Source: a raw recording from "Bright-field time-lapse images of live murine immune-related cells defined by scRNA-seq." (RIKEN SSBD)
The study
The depositors filmed single live mouse cells in bright field, then isolated each with an automated cell picker and profiled it by single-cell RNA sequencing, which assigned its type. One set covers three cell lines (T cell, leukemia, hematopoietic progenitor); the other covers primary peripheral blood mononuclear cells (CD4+ T, CD8+ T and B cells).

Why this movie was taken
It is one recording of many in the blood-cell set, made to pair live images with a sequencing-defined type; it was not chosen for any event. It shows one primary CD4+ T cell in a single greyscale panel: Nikon Ti2-E inverted microscope, 20x objective, one focal plane. There is no reporter; brightness is optical contrast and depends on focus. 30 frames, 1 min apart, 0 to 29 min. The field is 32 x 32 µm, enlarged 4x (bicubic) to 0.08 µm per pixel, so fine detail is limited. The crop appears to be re-centred on the cell in each frame (inferred), so travel cannot be read from position. No treatment, stimulus or control is recorded; medium, temperature and substrate are unknown. No frames were dropped or averaged.

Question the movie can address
What do the outline, size and internal texture of this cell look like over 29 min, and do they change?

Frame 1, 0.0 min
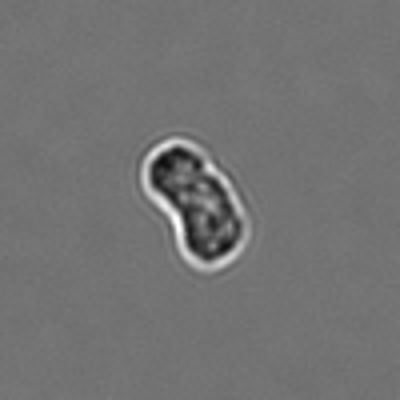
This CD4+ T cell is polarised rather than spherical at the start. A resting mouse T cell is known to be a small lymphocyte, roughly 6 to 7 µm across when round, with a large nucleus in a thin shell of cytoplasm. Its shape is set by cortical actin pulled by myosin II and linked to the membrane by ERM proteins, with microvilli and folds holding spare membrane. When chemokine or contact signals break that symmetry, actin polymerises at a front, myosin contracts the rear into a uropod, and the cell can crawl within minutes.

Here the cell measures about 10 by 5 µm, with a smaller lobe and a larger one joined at a shallow waist, indented on both sides. Such a waist could be a contractile ring of cortex travelling along a migrating T cell, or the neck between body and uropod; one frame cannot say which end leads. Cytokinesis is a less likely reading, because the cell is small, the waist is broad and primary blood T cells are mostly quiescent. The smooth, continuous edge, without blebs, suggests an intact membrane. The mottled interior probably mixes nucleus and organelles, which bright field cannot separate. With no stimulus recorded, the movie tests whether this shape is held or remodelled over 29 min.

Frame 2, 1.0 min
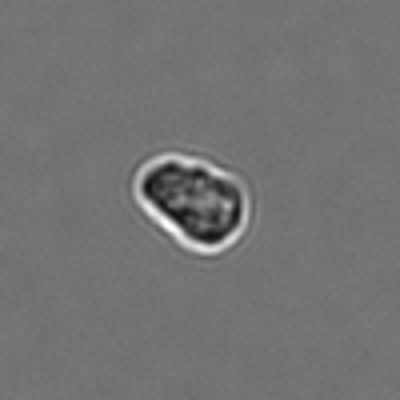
The T cell is actively remodelling: within one minute it shortens from about 10 to 8-9 µm, widens by roughly 1 µm across the middle, and largely loses its waist. One flank is now almost straight, while the other keeps only shallow notches. A division furrow would be expected to deepen, so this weakens the cytokinesis reading and favours a transient cortical constriction.

Probably myosin II tension around the waist relaxed, or the actin-rich cortex shifted along the cell, letting cytoplasm and the deformable nucleus spread into a broader body. Migrating lymphocytes are known to run through actomyosin-driven cycles of elongation and contraction (PMC4865483), and this could be one such step. The long axis has also turned, which could reflect steering or a loosely attached cell rolling; rolling could change the projected outline too, so not all the widening need be contractile. The rearranged interior fits either reading. The edge remains continuous and free of blebs, and neither end can yet be called the front.

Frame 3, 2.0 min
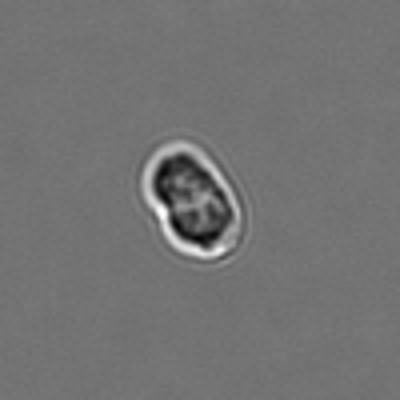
The T cell has pushed out a small, pale cap at one end, beside the larger lobe's tip, and its cortex has been reshaped again. The cap extends roughly 1 µm beyond the dark, granular body and lacks its texture, as expected of a thin protrusion that excludes nucleus and organelles. It is probably either an actin-driven lamellipodium, which would make this end the candidate front, or a bleb, where pressure lifts membrane off the cortex. Focus at a tilted end could mimic part of it, so whether it grows or retracts matters.

The flank that was nearly straight now carries a sharp notch, while the previously notched flank has smoothed out. Local myosin contraction could make such a one-sided fold, but a cell rolling about its long axis could also swap the flanks. Body length is little changed and the long axis has turned again. A one-sided indentation further weakens the cytokinesis reading, since a division furrow normally becomes a stable, encircling one.

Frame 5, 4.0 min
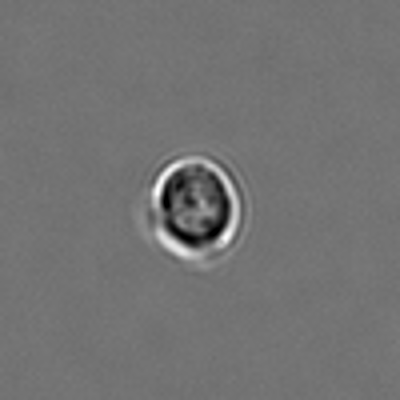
The T cell loses most of its polarity over these two minutes, rounding from an elongated body about 8 µm long to an oval of roughly 6.5 by 5.5 µm, close to the size of a resting lymphocyte. Most of the shortening falls in the second minute. Myosin tension probably became more even around the cortex, letting the cell and nucleus relax toward a sphere. A cell tipping up on end would also look shorter and rounder.

The pale cap is no longer distinct by 3 min, having retracted or been filled by the body, so it did not establish a lasting front. The sharp notch has smoothed out as well, and without two lobes cytokinesis is now very unlikely. By 4 min the cell carries two faint, thin projections, one on a flank and one at an end, each where the bright rim weakens. They could be small ruffles or blebs, suggesting that protrusion continues at competing sites rather than at one stable leading edge.

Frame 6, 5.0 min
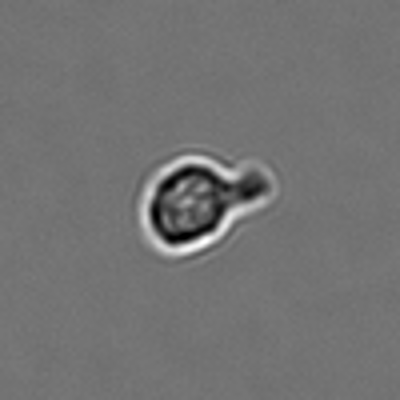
The T cell abruptly repolarises, going from a near-round oval to a hand-mirror shape within one minute. A rounded body about 6 µm across now carries a single knobbed projection reaching 3 to 4 µm beyond it, through a neck under 2 µm wide. The two faint projections seen at 4 min are gone. This one emerges from a flank that had been smooth if the cell kept its orientation, but a turn during the minute could have carried an earlier site there, so its origin is open.

The bulky nucleus has probably stayed behind, because a knob this small could hold little of it; the knob's lack of mottling is no guide, since its blurred edge suggests it lies out of focus. Its shape resembles a uropod, where in other T cells myosin II and ERM proteins gather and organelles collect. A new leading pseudopod or a large bleb would also fit, since direction of travel is hidden. The earlier rounding may have been partly a view down the long axis, with the projection pointing toward or away from the lens. Whether the neck persists should help separate a uropod from a transient bleb.

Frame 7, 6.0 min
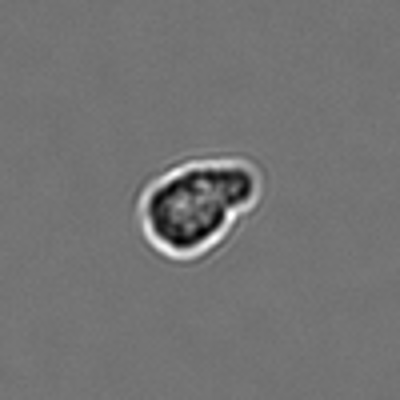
The T cell keeps its new polarity but draws the projection and body closer together: overall length falls by roughly 1 µm, and the thin neck widens to about 3 µm. One flank now runs almost straight from body to knob, while a sharp notch remains on the other, so the constriction has opened on one side only. Probably cortical myosin tension relaxed there, letting cytoplasm fill the neck, or the projection is being pulled back into the body.

The knob survives as a blunt lobe, so it is not a bleb lasting under a minute, though blebs can take one to two minutes to retract (PMC4632591). A shortening uropod, or a pseudopod that the body is flowing into, both fit. The lobe now has a crisp edge and a mottled interior like the body's; organelles may have entered it, or it may simply have come into focus.

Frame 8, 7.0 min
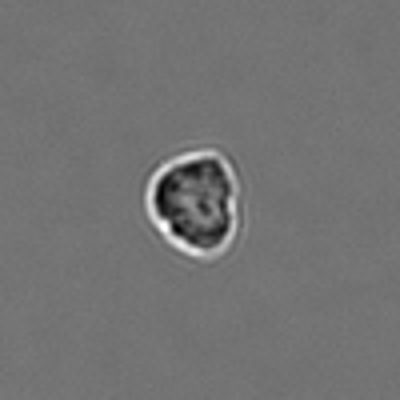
The T cell withdraws its projection completely and returns to a compact, lopsided body, shortening from nearly 9 to about 7 µm and widening slightly. The side now nearest the lost lobe is almost flat, and the outline's overall area falls by less than a tenth. This fits the lobe's contents being drawn back into the body, by myosin contraction or by falling protrusive pressure, better than the cell simply tipping on end, though rolling could contribute.

The projection was seen in only two frames, so it was visible for at least one minute but less than three. A failed pseudopod or a long-lived bleb fits such a short life; a stable uropod would have to be hidden now above or below the body, which one focal plane cannot exclude. This is the second loss of polarity in seven minutes, and no front or rear has yet been seen to persist.

Shallow notches now lie on roughly opposite flanks. They could mark a new weak cortical constriction, or be leftover folds. The rearranged mottling cannot be assigned to nucleus or organelles.

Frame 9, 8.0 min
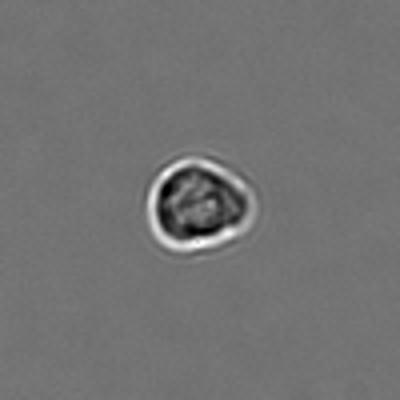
The T cell stays compact but regains a mild polarity, becoming a teardrop with a broad, rounded end and a blunt taper. It still measures about 7 by 6 µm, so it has redistributed its contents rather than visibly grown or shrunk. The opposed notches have largely smoothed out, leaving only a slight indentation beside the taper, so they did not tighten into a new waist.

Probably the cortex has become more evenly tensioned around the broad end, while actin-driven protrusion or local cortical weakness lets the other end bulge. The rim is paler and more diffuse at the taper, which fits a thin or tilted tip, although defocus there would look the same. It could be an incipient pseudopod or a tapering rear.

The previous frame also had a weaker rim at one end, so the cell may have partly turned, carrying an existing end to a new position. The mottling has rearranged too, which rolling or internal flow could explain. Whether the taper extends will show if this polarity is being reinforced.

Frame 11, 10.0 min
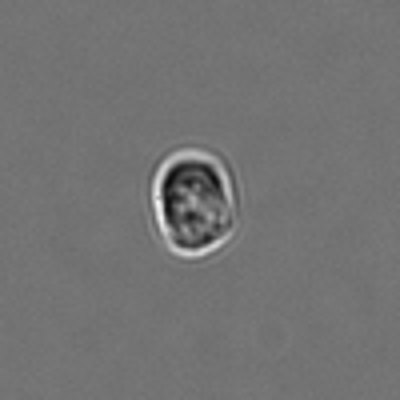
The T cell does not reinforce its teardrop polarity: the taper blunts instead of extending, and by 10 min the body is an oval of about 7 by 5 µm. Protrusive activity appears elsewhere. At 9 min a small, granular bulge with a weak rim rises beside the broad end, bordered by a sharp fold. It is probably a ruffle or bleb, where actin pushes outward or the cortex yields; its texture suggests that cytoplasm with organelles enters it.

By 10 min that bulge and fold are gone, and a weak-rimmed corner projects from one flank. The long axis has swung by roughly a right angle. At 9 and 10 min, one end shows a similar dark, arc-lined interior, so the cell probably turned as a whole. An in-plane turn alone would put the bulge on the opposite flank from the corner, so the cell also rolled or protruded at a new site. Neither site is yet a lasting front.

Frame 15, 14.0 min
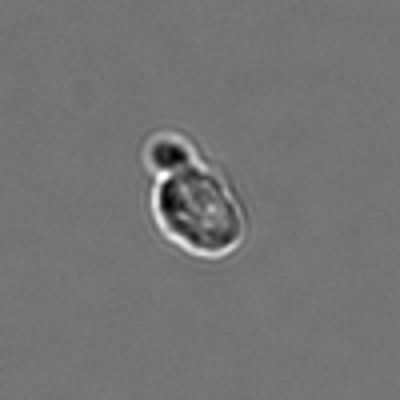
The T cell polarises strongly again at 14 min, setting a dark knob about 2.5 µm across on a body that still measures about 7 by 5 µm, so total length reaches roughly 10 µm. Before that, its cortex tried other shapes: a one-sided notch at 11 min, a rounder outline with one weak-rimmed flank at 12 min, then a half-moon with one slightly concave flank at 13 min. None lasted, so contraction and protrusion probably kept shifting around the cortex.

The narrow, sharply pinched neck recreates the hand-mirror shape of 5 min. Probably myosin tension squeezed cytoplasm through a locally yielding cortex, while the larger, stiffer nucleus stayed in the body. So small a knob would take less than a tenth of the cell's volume, too little to shrink the body visibly. Its recurrence also fits a single uropod that persists and is hidden above or below the body whenever the cell rolls.

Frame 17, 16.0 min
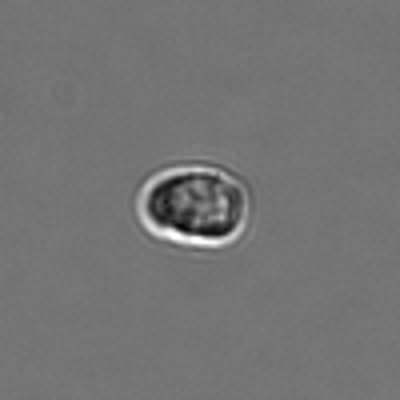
The T cell loses its knob within two minutes, ending its second hand-mirror episode much as it ended the first. By 15 min the knob has sunk to a low, broad-based cap rising little more than 1 µm above the body, which has rounded to about 6.5 by 5.5 µm. By 16 min no separate lobe remains, and the body is a smooth oval of about 7.5 by 5 µm.

The shortened, widened intermediate fits retraction, in which actin and myosin reassemble under the knob's membrane and push its cytoplasm back. The knob tilting over the body would look much the same, so shortening alone does not decide it. At 15 min a dark arc still separates cap from body, perhaps the nuclear edge or the cortex under a bleb.

Both episodes were visible for one to three minutes, favouring a transient protrusion, although a hidden uropod remains possible. The long axis has swung by roughly 60°, and a shallow notch beside the narrower end may be a remnant of the neck or a new fold.

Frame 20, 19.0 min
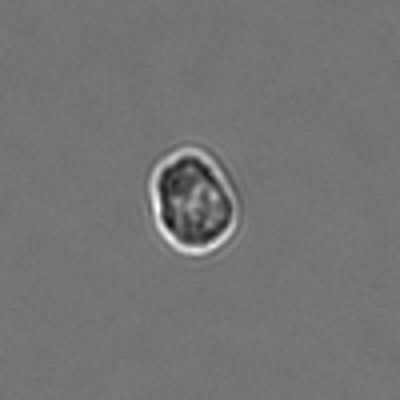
The T cell keeps a mild polarity but makes no third knob; a weak constriction forms and relaxes. At 17 min the notch left from 16 min gains a shallow partner on the opposite flank, setting off an end lobe about 2 µm long behind a dark internal arc. By 18 min this lobe has merged into a rounder body of about 7 by 5.5 µm, leaving one flattened flank. Probably myosin tightened a band of cortex and then relaxed before enough pressure built to squeeze out a neck. The arc could be folded cortex or the edge of the nucleus.

By 19 min the cell is egg-shaped and its long axis has swung by roughly 60 to 70° since 16 min, mostly in the last minute. The narrower end is darker at 16, 17 and 19 min, so one end may have persisted and turned with the cell, with the nucleus perhaps filling the broader part. Rolling or a newly formed taper remains possible. The similar projected size gives no sign of swelling or shrinkage.

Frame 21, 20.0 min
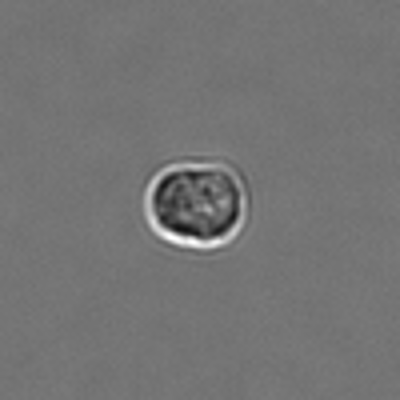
The T cell gives up its egg-shaped polarity within a minute, becoming a more symmetrical oval with two similarly broad ends. The narrow taper of 19 min has not extended into a knob. The body remains about 7 by 5.5 µm, so its contents have probably been redistributed with no visible change in size.

A flattened stretch of one flank now faces a small notch on the other, each near mid-length and backed by a dark inward wedge. Probably myosin is weakly tightening a band of cortex there, more centrally than at 17 min, although leftover folds or an indented nucleus would look alike. Similar opposed notches at 7 min faded, so this one need not become a neck or furrow.

The long axis has swung again, by roughly 60 to 70°. The darker half still lies at one end, which suits the whole cell turning, but a retracting taper with bulging flanks could also reorient the outline.

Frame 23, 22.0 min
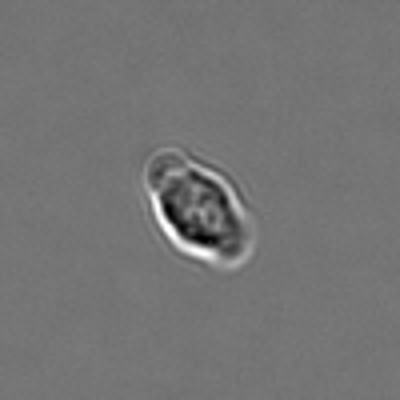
The T cell repolarises abruptly in the second minute, this time with protrusions at both poles. At 21 min it is still a compact body of about 7 by 5.5 µm with one flattened flank. By 22 min it is roughly 10 µm long and narrower, with a rounded cap about 2 µm high at one end and a smaller, blurred lobe at the other.

The cap is paler and thinner-rimmed than the earlier dense knobs, and a bright arc separates it from the granular body. That fits a bleb, in which fluid cytoplasm lifts membrane off the old cortex while the nucleus stays behind, or a thin actin-rich pseudopod. Narrowing of the body suggests that myosin squeezed its flanks and pressure escaped at weaker poles. Alternatively, the pale cap is a front and the darker lobe a uropod: a CD8+ T cell filmed the same way often carries a pale ruffling lobe opposite a narrow dark knob, the expected look of a polarised lymphocyte. Rolling could also have exposed a hidden projection.

The body is widest at its middle, so the notches at 20 min did not become a furrow, and these are unlikely to be the polar blebs of a dividing cell.

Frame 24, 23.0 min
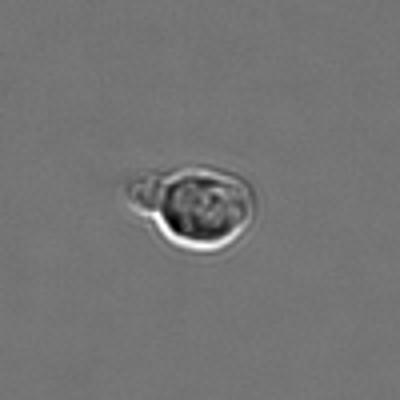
The T cell resolves its two-ended shape into a single-ended one, a third hand-mirror form. The smaller lobe has merged into a rounded pole, while the end that carried the cap probably now bears a narrower projection about 2.5 to 3 µm long. The body has shortened and widened to roughly 7.5 by 6 µm, so total length stays near 10 µm. Probably the flanks relaxed and the lobe's cytoplasm flowed back, while cortex tightened around the cap's base.

The cap was a smooth dome, but the projection is uneven, textured and weakly rimmed. A bleb can wrinkle as actin and myosin rebuild its cortex, but a simply retracting one should shorten, and this one reaches slightly further. Its pale, ragged look resembles the ruffling lobes of a polarised CD8+ T cell filmed the same way more than that cell's compact dark knob, so a ruffling pseudopod is somewhat likelier than a bleb or a uropod, although tilt could alter its apparent length and contrast. The axis has turned by about 40°, which suits the same end being carried round, but one-minute sampling cannot exclude a replacement projection.

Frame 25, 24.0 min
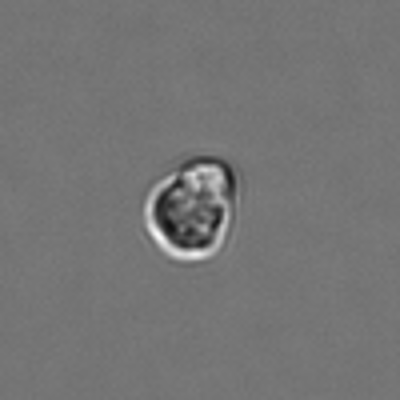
The T cell keeps a single-ended shape but becomes more compact: total length falls from about 10 to 8 µm, and the narrow projection gives way to a broad cap, roughly 4 µm wide and 2 µm high, on a rounded body. If this is the same projection, it has either been partly drawn back as its neck widened, or tipped up or down so that it overlaps the body.

Tilt has direct support here, because the cap's contrast is inverted relative to the body, with a dark rim around a bright interior, as expected if it lies at a different height from the focal plane. The protruding end has also swung by roughly 100°, so the cell is probably loosely attached and pivoting, although a new bulge could have replaced the old one. The cap's brightness therefore cannot show whether it is organelle-poor. A persistent projection remains possible, since shortening alone cannot separate retraction from tilt.

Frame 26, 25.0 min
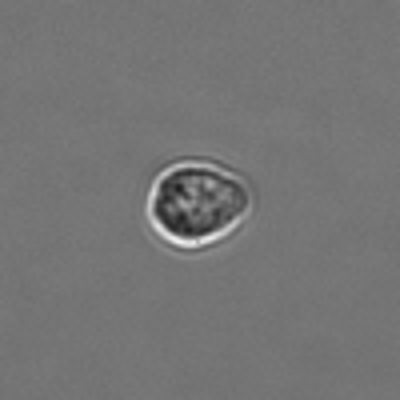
The T cell absorbs most of its cap into the body, ending the third hand-mirror form as a smooth teardrop of about 7.5 by 6 µm. Both notches at the cap's base have opened, leaving only a faint concavity on one flank. Probably myosin tension around the neck relaxed while cortical contraction returned the cap's cytoplasm to the body.

The tapered end now has the same contrast as the body, dark inside a bright though thinner rim, so it probably lies at a similar height. If tilt alone had shortened the projection at 24 min, levelling should have revealed its full length. It did not, which supports real retraction, although a lobe hidden above or below the body remains possible.

The protruding end has swung by roughly 60°, and the taper may be its remnant. This episode spanned three frames, so it lasted between two and four minutes, again favouring a transient protrusion over a stable uropod.

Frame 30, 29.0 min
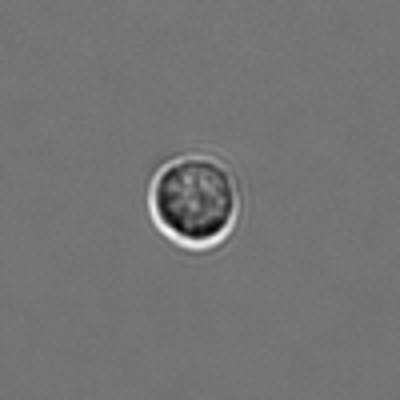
The T cell loses its polarity and finishes with a nearly circular outline, about 6.5 µm across, the roundest shape in this movie. The taper of 25 min broadens by 26 min into a two-ended oval with a one-sided notch, and most of the rounding comes in the next minute. Probably cortical tension evened out, letting the cell and its nucleus relax, although a view down the long axis would look similar.

The cortex is not yet quiet: a pale, weak-rimmed patch at 27 min and a pointed corner beside a notch at 28 min suggest small ruffles or blebs, each gone a minute later. The edge stays intact and projected area matches the other near-round view at 4 min, so this is not evident swelling, shrinkage or death.

Over 29 min the cell polarised repeatedly without visibly stabilising a front or rear. In chemokine-stimulated T cells, protrusions are proposed to form in all directions before ERM proteins gather in a uropod (PMC3619129); this cell could be stuck at such a stage, but nothing here reports ERM proteins or a stimulus. The final rounding may be just another pause, since the similar one at 4 min preceded a hand-mirror shape. Without travel data, migration and activation remain untested.

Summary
A T cell's shape is known to depend on cortical actin, myosin II tension, internal pressure and the large, stiffer nucleus. This CD4+ T cell kept breaking and restoring its symmetry over 29 min. It began as a two-lobed body of about 10 by 5 µm, lost its waist by 1 min, and was nearly round at 4 min. By 5 min it had extended a narrow-necked knob, which was gone by 7 min. A second knob appeared at 14 min and was no longer visible by 16 min. Weaker tapers and notches came and went until 22 min, when both poles protruded. One projection dominated at 23 min, shortened into a broad cap at 24 min and was nearly absorbed by 25 min. The cell was almost circular, about 6.5 µm across, at 29 min. Probably myosin tension and local actin assembly or cortical weakness shifted around the cell without fixing a lasting front, although rolling could have hidden or exposed some protrusions.

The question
The movie answers the question partly. It is clear on outline: the cell alternates between compact forms (4, 8, 21, 29 min), waisted or notched forms (0, 2, 17 min) and knobbed or capped forms (5, 14, 22–24 min), often changing within one minute. This is not how every cell in the set looks: a B cell filmed the same way stayed round, and three other CD4+ T cells, two near-round and one irregular, made no narrow-necked knob. For size, length varies from about 6.5 to 10 µm. Projected area is largest in the elongated forms and drifts down by about a tenth from the first ten minutes to the last, but the two roundest views, at 4 and 29 min, agree at about 32 µm². The drift may therefore reflect shape, tilt or focus; volume is not measured. Internal texture is mottled and rearranges throughout, as it also does in the round B cell, so it need not follow shape change; one focal plane cannot separate nucleus from organelles, or internal flow from rolling. The edge stays intact and no division occurs. Cause, migration and activation state remain unanswered.

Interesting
1. The cell shows clear hand-mirror shapes at 5, 14 and 23 min. The roughly nine-minute spacing could reflect cycles of cortical tension and release, or chance. Confidence is high for recurrence, low for rhythm. Filming many cells for longer, at seconds per frame, with and without myosin II or ROCK inhibition would test it.

2. The protrusions may differ in kind. The knobs at 5 and 14 min are dense, whereas the projection at 22–23 min is pale, set off by a bright arc and then ragged. A CD8+ T cell in the same set often carries a narrow dark knob opposite a pale ruffling lobe, so the dense knobs may be uropod-like and the pale one a front or a bleb. Confidence is low to moderate because focus alters contrast. Fast 3D imaging of F-actin, membrane and ERM proteins would separate bleb, pseudopod and uropod.

3. The long axis swings by 60–90° in about a fifth of the one-minute steps, about 40° root-mean-square overall, suggesting loose attachment. By estimate, Brownian rotation alone could turn a free 7 µm cell about 40–50° per minute, so active steering is not required; shape change also reorients the outline. Confidence is moderate. Uncropped 3D tracking on ICAM-1 versus a non-adhesive surface would test this.

